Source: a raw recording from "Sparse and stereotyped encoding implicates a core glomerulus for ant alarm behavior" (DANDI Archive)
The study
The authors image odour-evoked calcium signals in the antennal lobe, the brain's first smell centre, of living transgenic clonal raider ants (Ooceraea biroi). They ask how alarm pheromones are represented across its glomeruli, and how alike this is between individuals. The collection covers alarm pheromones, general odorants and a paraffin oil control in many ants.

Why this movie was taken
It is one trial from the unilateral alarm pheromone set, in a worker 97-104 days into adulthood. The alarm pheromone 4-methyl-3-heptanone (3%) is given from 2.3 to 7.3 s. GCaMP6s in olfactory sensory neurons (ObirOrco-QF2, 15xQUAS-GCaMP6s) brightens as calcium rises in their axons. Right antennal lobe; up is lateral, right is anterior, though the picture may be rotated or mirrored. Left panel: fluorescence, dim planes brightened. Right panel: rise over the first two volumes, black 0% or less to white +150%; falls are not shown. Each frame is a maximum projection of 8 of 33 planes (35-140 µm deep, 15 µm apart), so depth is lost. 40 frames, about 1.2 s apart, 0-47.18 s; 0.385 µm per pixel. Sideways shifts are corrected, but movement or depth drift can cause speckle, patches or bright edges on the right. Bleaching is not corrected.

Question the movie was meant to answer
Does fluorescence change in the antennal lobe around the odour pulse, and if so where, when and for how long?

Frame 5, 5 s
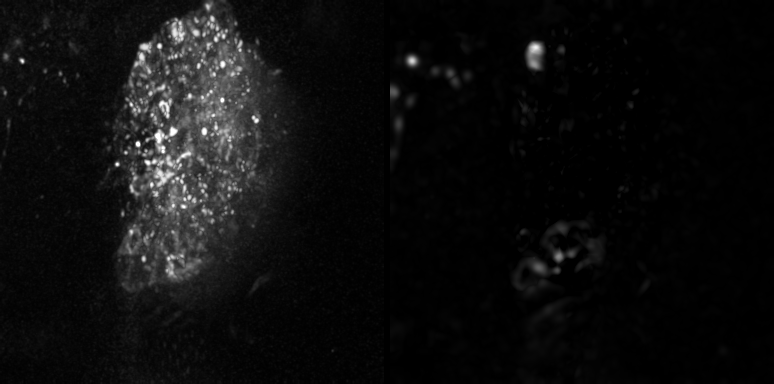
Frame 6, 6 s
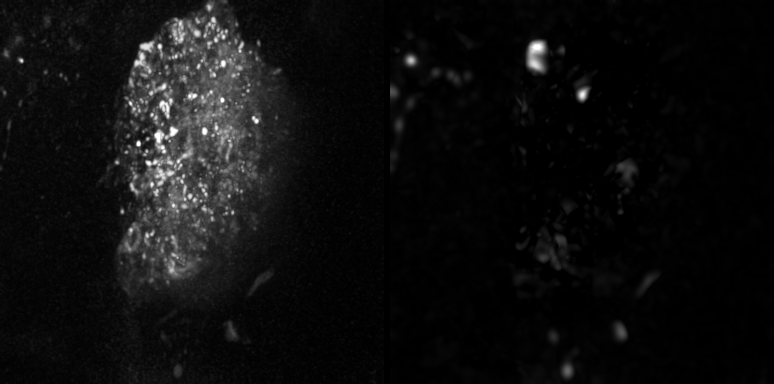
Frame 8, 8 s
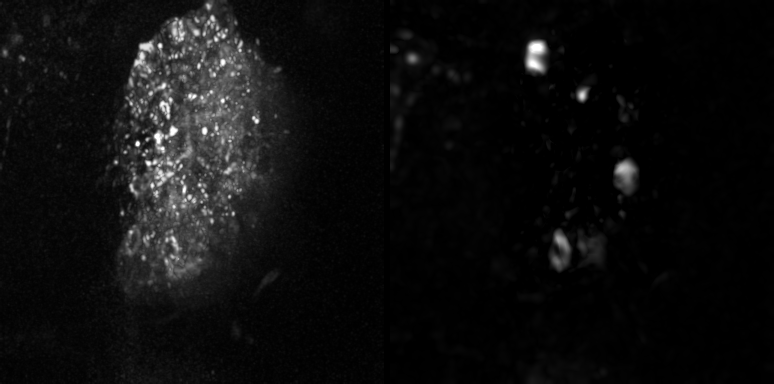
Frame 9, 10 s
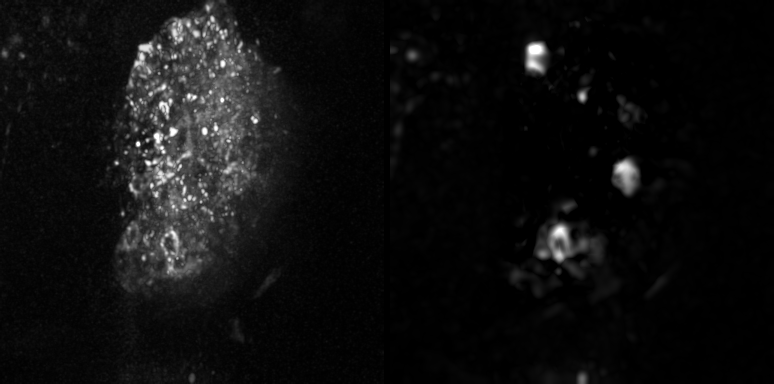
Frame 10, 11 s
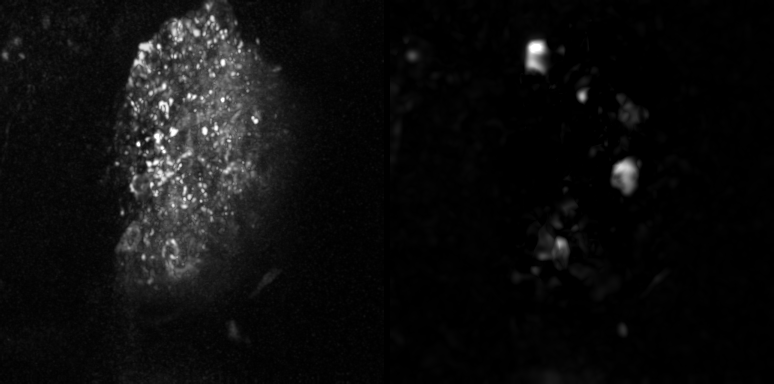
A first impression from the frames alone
A posterior-lateral response far outlasts the 5 s pulse. The lateral part brightens by 5 s, holds near the display ceiling for tens of seconds and is still clearly raised at 47 s, about 40 s after odour offset. The anterior glomerulus in the same trial is near rest by about 28 s and the outside fibres by about 15 s. From established knowledge, GCaMP6s decay alone normally takes seconds. Inference: these axons may keep firing, have a receptor that unbinds slowly or is sensitive to residual odour, or clear calcium slowly. A neuron group with a long after-response could hold an alarm state after a brief cue. Bleaching is not corrected, so the decline seen is if anything faster than the calcium decline. A lasting shift of bright axons remains an alternative.

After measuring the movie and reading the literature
One ant smell-centre spot stays lit after alarm
In one ant, a tiny spot at the edge of the brain's smell centre lit up during a 5-second puff of alarm scent and kept more than half of that rise 40 seconds after the puff ended, in both of the trials with that scent that we opened, but it did not last that long in either of two other ants.

When this ant received 5 s of the alarm pheromone 4-methyl-3-heptanone, a glomerulus-sized spot at the posterior-lateral edge of the antennal lobe brightened by 4.8 s and had not faded by half when the clip ended, 40 s after the pulse. This holds in 2 of 2 trials of this odour in this ant and in 0 of 2 other ants, so it is a property of this animal's channel so far, not of the species.

In the main trial 68% of the peak remained once lobe-wide dimming was corrected, 63% on the display measure. The second trial kept 57-61%. The anterior glomerulus in the same volumes had halved by 15.7 s and reached zero; the medial half of the patch had halved by 24 s. The first reader was right to limit the claim to the lateral part.

Movement is an unlikely cause. Local sideways shift stayed under 0.5 px, and the averaged late rise (+155%) exceeds every other window in the lobe (maximum +59%). In single late volumes the spot beat all other windows in only 3-5 of the last 6, though it stayed above the 99.7th percentile throughout. Pattern similarity falls late, more so in the second trial. Depth was not registered, and the projection takes the largest change over 8 planes, so merging of depths is possible.

Elsewhere the evidence is mixed. In a second ant a posterior-lateral spot faded to 12%; in a third none was seen. Heptanol in the first ant is unusable late because of drift. In a fourth ant another alarm odour drove an anterior glomerulus that rose until about 40 s. Matching glomeruli between ants is my inference.

Why it lasts is untested. Other glomeruli share the indicator and recover, so its decay alone is not enough. In the main trial the earliest region is also the last to fade, as residual odour on a sensitive channel would give, but over 16 regions onset does not predict duration (rho 0.12). Slow receptor shut-off has a precedent: fly receptors firing for minutes after half a second of odour (PMC4735300). Slow calcium clearance remains possible. Nothing here bears on an alarm state.

The source Cell paper could not be opened and may plot this. Its follow-up comments only on slower decline of 3-hexanone in PG_b with age. What is left as new is narrow: a case in an ant, in axon calcium. Decisive tests: odour measured at the antenna, unprojected planes, several-minute recordings, vehicle control and lower doses.

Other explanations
1) Lasting depth shift of bright axons (about 6%). For: no depth registration, medial half flickers, pattern correlation falls late; patch signal and texture stability correlate 0.42 in the second trial. Against: odour-locked onset in both trials, local shift under 0.5 px, no such correlation in the main trial (-0.13) or in second-trial frame-to-frame changes (-0.09; main 0.29), null exceeded. 2) Residual odour read by a high-affinity channel (about 28%, in the family above). For: earliest on and latest off in the main trial; vial delivery with 200 mL/min carrier air could leave a tail (related Methods). Against: onset does not predict duration over all 16 regions; in 16000614 a late-onset (10.9 s) spot outlasted the early ones, and in 15998337 (another odour) the late-onset glomerulus persisted while the early one faded. 3) Slow receptor termination or retention at the sensillum (about 37%). For: published precedent. Against: never tested here. 4) Slow calcium clearance or indicator saturation in these axons (about 23%). For: small bright spot, possible saturation. Against: same indicator recovers within seconds to tens of seconds elsewhere; fitted tau 65-97 s, extrapolated. 5) Circuit feedback or lost presynaptic inhibition (about 6%): untested.

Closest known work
Nearest: PMC4735300 (passages opened): a 0.5 s pulse of methyl 2-propenoate leaves Drosophila ab1A/Or42b neurons firing about 60 spikes/s above baseline for several minutes, and methyl propionate for nearly 220 s; receptor-specific. Same: brief odour, one channel far outlasting others. Differs: fly, spikes, not a pheromone, mechanism tested. Left as new: an ant alarm pheromone, seen in axon calcium, in one ant, unless the unread source paper shows it. PMC11265976 (opened): same ant, indicator and odour, slower decline of 3-hexanone in PG_b with age; differs in odour, and probably in glomerulus and duration. PMC5960692 (passages): a prolonged class of odour responses in fly receptor axons after 10 s stimuli. PMC4994068 (passages): strong pulses give sustained post-pulse firing and prolonged presynaptic calcium in fly OSNs, over seconds. PMC6581506 (passages): fly ORN axon calcium stays sustained on long timescales, but during stimulation. PMC10334690 source paper: not openable.

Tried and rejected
Sideways shift: rejected. Depth shift: unlikely, not excluded, since planes were projected. Repeated frames: none. Display saturation as the cause: rejected, as the unclipped left panel shows it. Bleaching: opposite direction; without correction the late rise is still 0.60. Baseline choice: three baselines agree. Projection: the right panel takes the largest dF/F over 8 planes, which biases all places upward and could mix glomeruli at different depths or swap planes when tissue moves; the null windows carry the same bias, so it does not by itself make this spot, but it could merge two depths into one. No temporal averaging; 8 of 33 planes were used, so a depth excursion between planes could be missed. Onset order as evidence for high sensitivity: suggested by the main trial, not supported over 16 regions. Heptanol trial as a repeat: rejected. Late speckle in 16000614 and 15992793 has weak early response. Searches for the Cell paper found nothing.

